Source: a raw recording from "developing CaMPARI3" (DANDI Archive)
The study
CaMPARI is a fluorescent calcium sensor that violet light converts permanently from green to red while calcium is high. Its fluorescence also dims reversibly on binding calcium, opposite in sign to GCaMP. The authors expressed CaMPARI1 and candidate variants in mice with viral vectors and compared them by two-photon imaging of the living visual cortex.

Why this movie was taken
It is one of many recordings made to compare variants. Living mouse phpV9-3 expresses CaMPARI1 variant 9 after retro-orbital injection of a PHP.N-capsid virus; visual cortex, 180 µm deep by the recording's name, 950 nm excitation. It was recorded during visual stimulation, type and timing not stored. Left: fluorescence; active neurons get darker. Right: the same area, fall below each pixel's 85th percentile in this clip, in noise units, so dimming is white; faint flickering mottle is noise. The clip runs 0 to 59.6 s, 150 frames, each averaging 12 raw frames, smoothed in time and space. It covers raw frames 1-1800 of 9640 and a 172x172 px crop of a 512x512 field, both placed using the authors' traces, not at random. No motion or bleaching correction; movement, bleaching, stray light or vessel shadows can also show. Scale not recorded; contrast fixed.

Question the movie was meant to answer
Does this variant's fluorescence change during the recording, and if so where, when and how?

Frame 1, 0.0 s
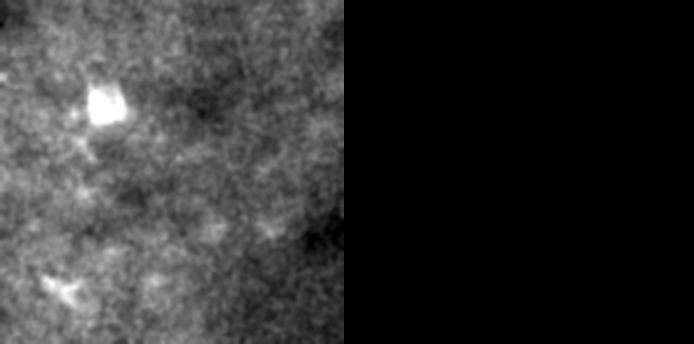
The field is living mouse visual cortex, probably upper layer 2/3 given the 180 µm depth, where neuronal cell bodies sit within neuropil, a dense felt of dendrites and axons. The virus has made these cells express CaMPARI1 variant 9. When a neuron fires, calcium enters through voltage-gated channels, binds the sensor's calmodulin and reversibly dims its green form; pumps and exchangers then clear the calcium and fluorescence recovers. No violet light is mentioned, so the recording tests this reversible dimming during visual stimulation rather than permanent conversion.

One compact cell body far outshines its surroundings, and a short forked structure, perhaps a dendrite or glial process, is the next brightest. The cell probably carries much more sensor, though autofluorescence is possible; brightness alone does not report its calcium. Most of the signal is diffuse neuropil, with few distinct somata, and the darker patches may be vessels, their shadows or weakly labelled cells.

The dimming map is empty, without even noise mottle, so the whole field starts near its upper brightness for this clip. That fits low calcium everywhere, but so uniform a start could equally reflect later bleaching, drift or a light offset. Only local, recovering dips would point to activity.

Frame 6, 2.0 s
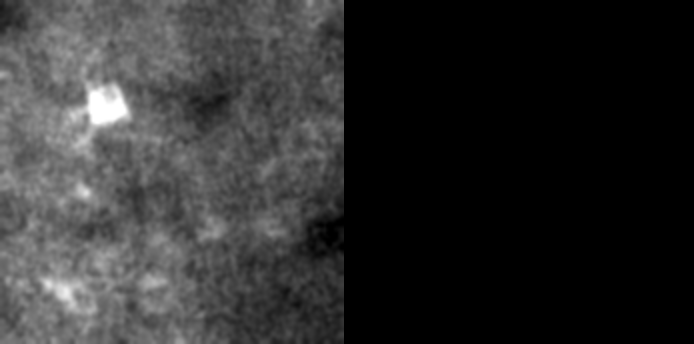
The tissue is probably shifting slightly through the focal plane, and no neuron shows a convincing calcium response yet. Over these 2 s the forked structure gradually loses its sharp arms, while a thin process beneath the bright cell comes to join its body and a small spot farther below sharpens. Calcium binding would dim a cell in place. It would not bring one process into view as another fades, so a small axial drift, from brain movement or settling, explains this better. The joined process suggests a dendrite or glial branch of the bright cell, whose upper part also now shows a dimmer patch, perhaps its nucleus or simply a different optical slice.

The neuropil also looks slightly dimmer, yet the dimming map stays empty. It would miss any fall that remains above a pixel's 85th percentile, so its emptiness is weaker evidence for low calcium than I first suggested. Drift, bleaching or a light change could explain this broad fall.

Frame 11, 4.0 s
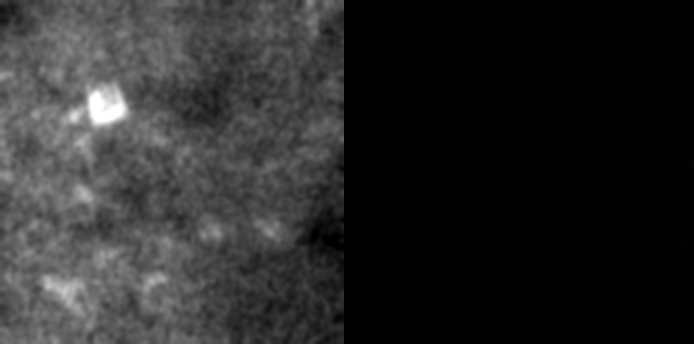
The tissue still appears to be moving through the focal plane, with no convincing calcium response in any neuron. The forked structure regains its three arms by about 3 s, then blurs again. Meanwhile the process beneath the bright cell separates from its body, and a thin fibre on the cell's other side shows briefly before fading. A spot near the dark patch and a small arc, perhaps one cell's cytoplasmic rim, sharpen as other structures weaken. Such mixed gains and losses fit changing optical slices better than calcium binding. The arms' return argues against one-way settling; the brain probably shifts back and forth over seconds, which is slower than breathing.

The neuropil's decline pauses from about 2.4 to 3.2 s, then resumes abruptly, losing about 4% by 4.0 s. The earlier slow part fits bleaching, or light-driven switching of the sensor, as scanning starts: two other recordings of this study that begin with the first scan also lose 2-7% in their first 2 s. The abrupt step does not fit bleaching; a focus shift, falling stray light or calcium entering many fibres together could cause it. The bright cell's dimmer interior patch widens in the same step, partly because the display ceiling had hidden it, so this need not mean the cell fired. The dimming map remains essentially empty, so brightness is still high relative to the rest of the clip.

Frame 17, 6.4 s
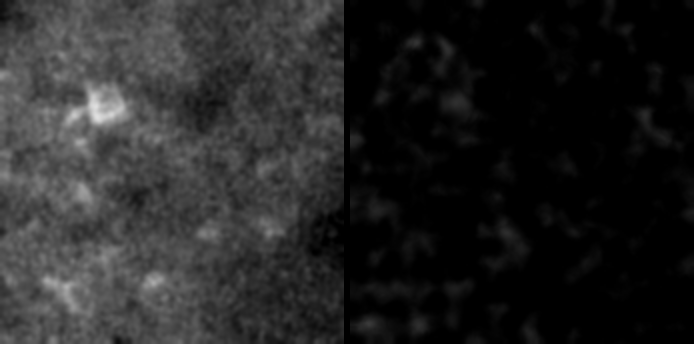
The bright cell dims clearly, and part of this dimming is local to it, so a calcium rise is already a candidate beside a changing optical slice. The neuropil drops with it only until about 4.8 s and then holds level, while the soma goes on to lose about another 10% by 6.4 s. Its interior darkens more than its rim until the body looks like an outlined shell. That fits a section passing nearer the nucleus, if the sensor is excluded from it, although display saturation hid part of the interior until about 5 s. At the same time a process on the cell's side lengthens into a thin oblique branch, while the one beneath shrinks to a spot. Calcium binding would not redraw the branches, but it could add to the cell's dimming.

The neuropil's fall is a step rather than a slow fade: it loses about 8% between 3.6 and 5.2 s. Scattered dimming appears on the map from about 4.8 s, as tissue crosses its 85th-percentile reference, and a faint patch lies over the bright cell by 6.4 s. So sudden a shared fall could come from a focus shift, a loss of stray light or synchronous calcium in axons and dendrites, and the movie does not separate these. No soma has yet dipped and recovered.

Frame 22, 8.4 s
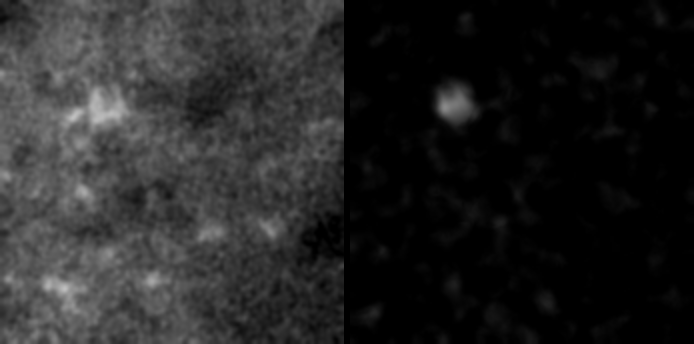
The bright cell now dims more than its surroundings, which makes a calcium rise a stronger candidate, though it is still unproven. The faint patch over its body builds most clearly from 7.2 to 8.0 s, fills most of the soma, and begins to ease by 8.4 s. From 6.4 to 8.0 s the soma loses about 8% while the neuropil loses about 1%, so bleaching or a field-wide light loss alone cannot explain it. If the cell is a neuron, repeated firing over these seconds could load its cytoplasm with calcium faster than pumps clear it, dimming the sensor.

Focus still competes as an explanation, but less strongly. The cell's outlined shell opens at the top and its side branch persists, so the optical slice may still be changing. The forked structure, however, keeps a steady contrast against the neuropil as the soma dims, and one of its arms is returning by 8.4 s. A bright cell also scores higher in noise units for the same fractional fall. A full recovery with unchanged shape would favour calcium; only its first hint has appeared.

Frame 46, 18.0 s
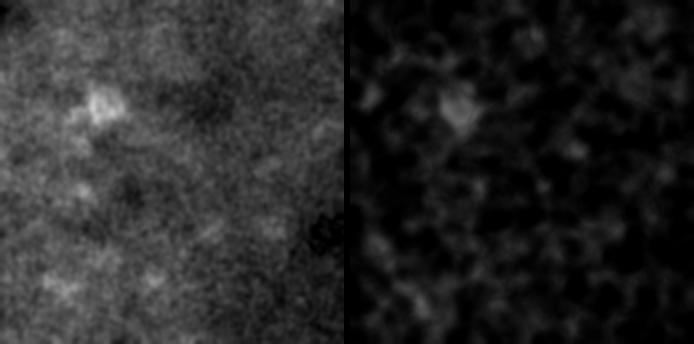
The bright cell has recovered from its first dip and then dimmed a second time, which strengthens the case for calcium transients, though focus is not excluded. It brightens until about 11.2 s and its patch leaves the map, so pumps and exchangers may have cleared the calcium. It does not regain its brightness of the first seconds, and neither does the neuropil, which suggests some early bleaching or lasting focus change beneath the reversible dips.

The second dip comes in two stages. From 12.0 to 13.2 s neuropil, fork and soma fall together, the soma by about 14% and the neuropil by about 5%. The soma then holds, and from 14.8 to 16.0 s loses a little more, reaching its minimum at about 16-17 s before easing by 18.0 s. During this second stage the neuropil hardly changes and the fork has regained its arms, so the later dimming is local to the cell and poorly explained by focus. The shared first stage is more ambiguous: stimulus-evoked calcium in many axons and dendrites could dim neuropil together, but stray light or axial movement could too. The neuropil's return at 10.0 to 11.6 s shows that bleaching alone cannot explain the early decline.

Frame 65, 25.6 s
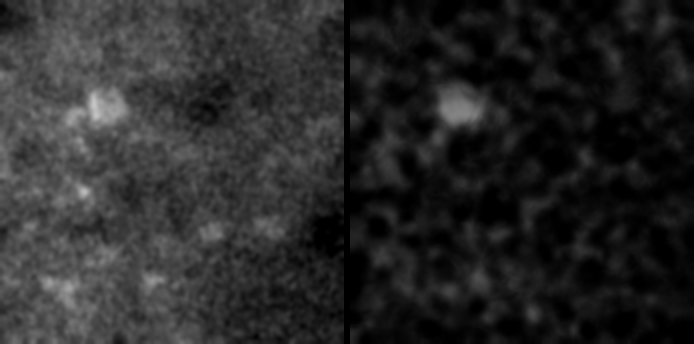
The bright cell now reaches its lowest brightness so far, with the lopsided time course expected of a calcium transient. It recovers until about 19.6 s, though not to its 11 s level, then falls by about 16% from 20.0 to 22.0 s. It remains strongly dim through 24.4 s and has only partly recovered at 25.6 s. If it is a neuron, a burst of firing could load the soma quickly, while slow pump clearance and calcium release from the sensor prolong the recovery.

The neuropil and forked structure also dim from 20.4 s, but both regain about half of their loss by 23.2 s, when the soma has regained only a fifth. As the fork's arms fade, the cell's side branch stays as bright as before or brighter and a nearby spot remains visible. Loss in one structure beside gain in another points to a brief focus shift, perhaps alongside shared neuropil activity; light loss alone would dim them all. The soma's persistence after the fork begins to return favours a local calcium rise, but the neuropil dips again at 24.4 to 25.2 s, so the tail is not purely local.

This fall begins about 8 s after the one near 12.4 s, as a timed stimulus could produce, but two intervals cannot establish that.

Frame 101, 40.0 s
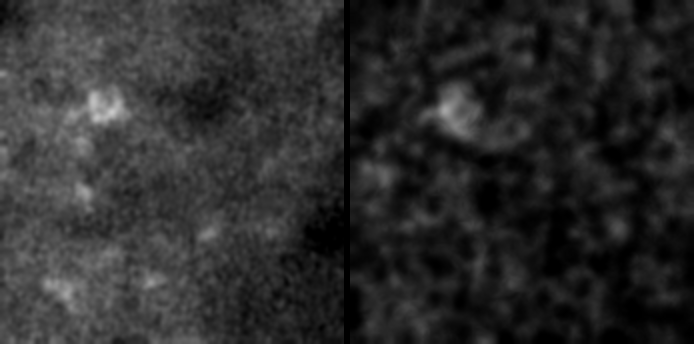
The bright cell goes through two more complete rounds of dimming, which shows that its sensor still responds reversibly. It recovers by 27.6 s, dims by about 19% at 29.6 s, and climbs back by 35.6 s; the crescent still visible at 31.6 s is the tail of that dip. From 36.0 to 37.2 s it dims again by about 17%. The neuropil, down by about 5%, has regained more than half of its loss by 38.8 s, while the soma turns down a second time at 39.2 to 39.6 s and is only slightly brighter at 40.0 s. That late, local dimming is what lingering or renewed calcium would give.

Both dips open with a fall shared by neuropil and fork, starting near 28.4 and 36.0 s. With those near 4.0, 12.4 and 20.4 s, the falls recur every 8 s. Another recording from this mouse, at 120 µm and also starting with its first scan, falls at nearly the same moments, and its own bright soma dims too, so the rhythm is probably set by the stimulus. A related CaMPARI study of mouse visual cortex showed drifting gratings for 4 s, separated by 4 or 8 s of grey (PMC9871923). Timing alone does not show what dims: the fork loses nearly half its contrast at each fall, so stimulus-locked movement may accompany neural calcium. By 40.0 s the fork's arms have returned, the soma looks like an open shell, and dimming spreads along a curved band beside it, a calcium-loaded process or a displaced edge.

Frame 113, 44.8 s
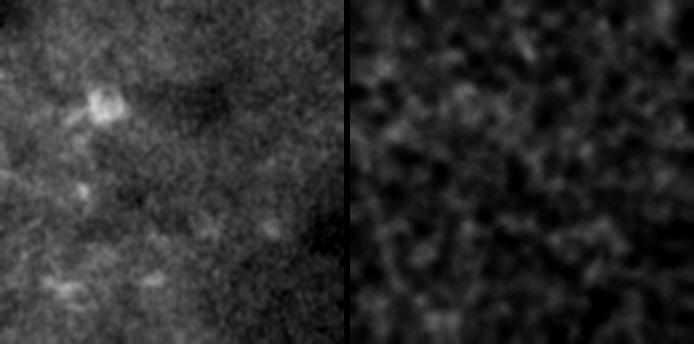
The bright cell has regained only about half of what it lost in the 36 s dip when another field-wide fall arrives. Its dimming patch, still clear at 40.0 s, is faint by 40.8 s, and the curved band beside it is gone. The neuropil barely changes in that step, so the soma's brightening is its own, as expected if calcium leaves the cytoplasm and frees the sensor.

The neuropil then dims across the field by about 3%, reaching its low at 42.4 s and regaining about half by 44.0 s. This time the cell adds little: it falls about 5% and returns close to its earlier level by 44.0 s, against 17% and several seconds at 36 s. A shared fall therefore need not bring a strong somatic response, which supports a separate local source for the deeper dips.

The timing also departs from the 8 s rhythm: this fall comes about 6 s after the last, and no clear field-wide fall follows near 44 s. A repeating stimulus could still be running, with responses that vary between gratings or weaken with repetition, but spontaneous activity or movement must contribute too. By 44.8 s the fork has flattened and the oblique branch has returned while the soma stays at its 44 s level, so a shift in focus does not always dim this cell.

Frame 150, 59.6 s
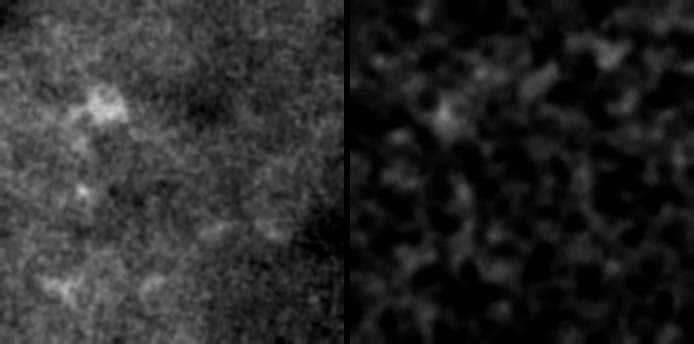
The bright cell dims two more times, and the last episode resembles a somatic calcium rise. After a slight dip near 45.6 s it recovers by about 48 s and holds until 49.6 s. It then loses about 8% by 51.2 s, together with a 3% fall in neuropil, and returns by 54.0 s. From 54.4 s it falls again, about 10% in all by 56.4 s, is still dim at 58.8 s and has only partly recovered at 59.6 s, when the clip ends. The onset of about 2 s and slower return fit calcium entry during firing, if this is a neuron, followed by slower clearance and release from the sensor.

Focus explains the last dip less well than earlier ones: the soma's outline changes little and the fork keeps its arms, losing about a sixth of its contrast where earlier shared falls took nearly half. The neuropil starts to return by 57.2 s while the soma stays dim, though it sags again near 58 s. The 51 s dip is nearly as deep in the soma but shorter, so duration separates the two better than size.

Variant 9 therefore probably reports repeated, reversible calcium rises in this one cell. No other soma responds convincingly. The last two falls, near 50 and 54 s, do not keep the earlier 8 s spacing, so the cell's dips are probably not all driven by the stimulus.

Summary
CaMPARI1 variant 9 dims when calcium binds it and brightens when calcium leaves, so a firing neuron should dip and recover as pumps clear calcium. In the first seconds the field fades, partly from bleaching or light-driven switching as scanning starts, and the cell never regains its first brightness. From about 4 s the bright cell dims repeatedly and reversibly in place, with minima near 8, 16, 22, 29.6, 37 and 56 s and a shorter one at 51 s; the last is unfinished when the clip ends.

Many dips open with a fall shared by neuropil and a forked structure, after which the soma usually stays dim longer. The first five shared falls start near 4.0, 12.4, 20.4, 28.4 and 36.0 s, every 8 s; later ones, near 42, 50 and 54 s, break the pattern. A calcium rise in this cell, partly timed by the stimulus and mixed with focus shifts and shared neuropil changes, best explains the movie.

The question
The movie answers partly. Fluorescence does change reversibly, chiefly in one bright cell body, by about 8-19% per dip after the first, for about 2-7 s. In the 2-4 s after each of the first five shared falls began, the soma had dimmed 8-13% more than its surroundings, comparable to the median peak response of about 10% reported for CaMPARI1 neurons in mouse visual cortex (PMC9871923). The best evidence is 6.4-8.0 s, 14.8-16.0 s and 54.4-58.4 s, where the soma dims or stays dim with little change in the fork. Recovery between dips argues against bleaching alone. Calcium is probable but unproven, because at about 13, 22, 29 and 37 s the fork fades as well and some branches do not, which marks a changing optical slice. No other soma responds convincingly. Stimulus times are not stored, so a visual response is inferred from the rhythm and not shown.

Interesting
1. Some somatic dips have two minima, at 37.2 and 39.6 s and at 56.4 and 58.4 s. At 39.6 s the neuropil does not dip, so a second burst of firing is plausible; at 58 s it does, so movement or shared activity could split the dip. Confidence is low. Simultaneous electrical recording, or a red structural marker to track motion, would test this.

2. The 8 s rhythm is probably the stimulus. Another recording from the same mouse, 60 µm shallower and also starting at its first scan, falls at nearly the same times, and its bright soma dims with it. A related study showed gratings in 8 directions, 4 s each, with 4 or 8 s of grey between, five times over (PMC9871923); with 4 s of grey that takes 320 s, close to the 9640 frames recorded here at 30 per second. If grey came first, gratings would start at 4, 12 and 20 s. Clips from three other mice lack clear falls locked to this rhythm, so a light artefact common to all recordings is unlikely, but stimulus-locked movement in this mouse is not excluded. Confidence is moderate. Averaging all 40 presumed presentations against the stored stimulus, with a calcium-insensitive sensor as control, would test this.

3. The responding cell far outshines its neighbours. It may carry more viral genomes, making its dips easier to detect, or be a glial cell; autofluorescence would not dim this way unless focus alone caused the dips. Its identity is uncertain. Later staining for neuronal and glial markers would identify it; comparing fractional dips across expression levels would test for detection bias.

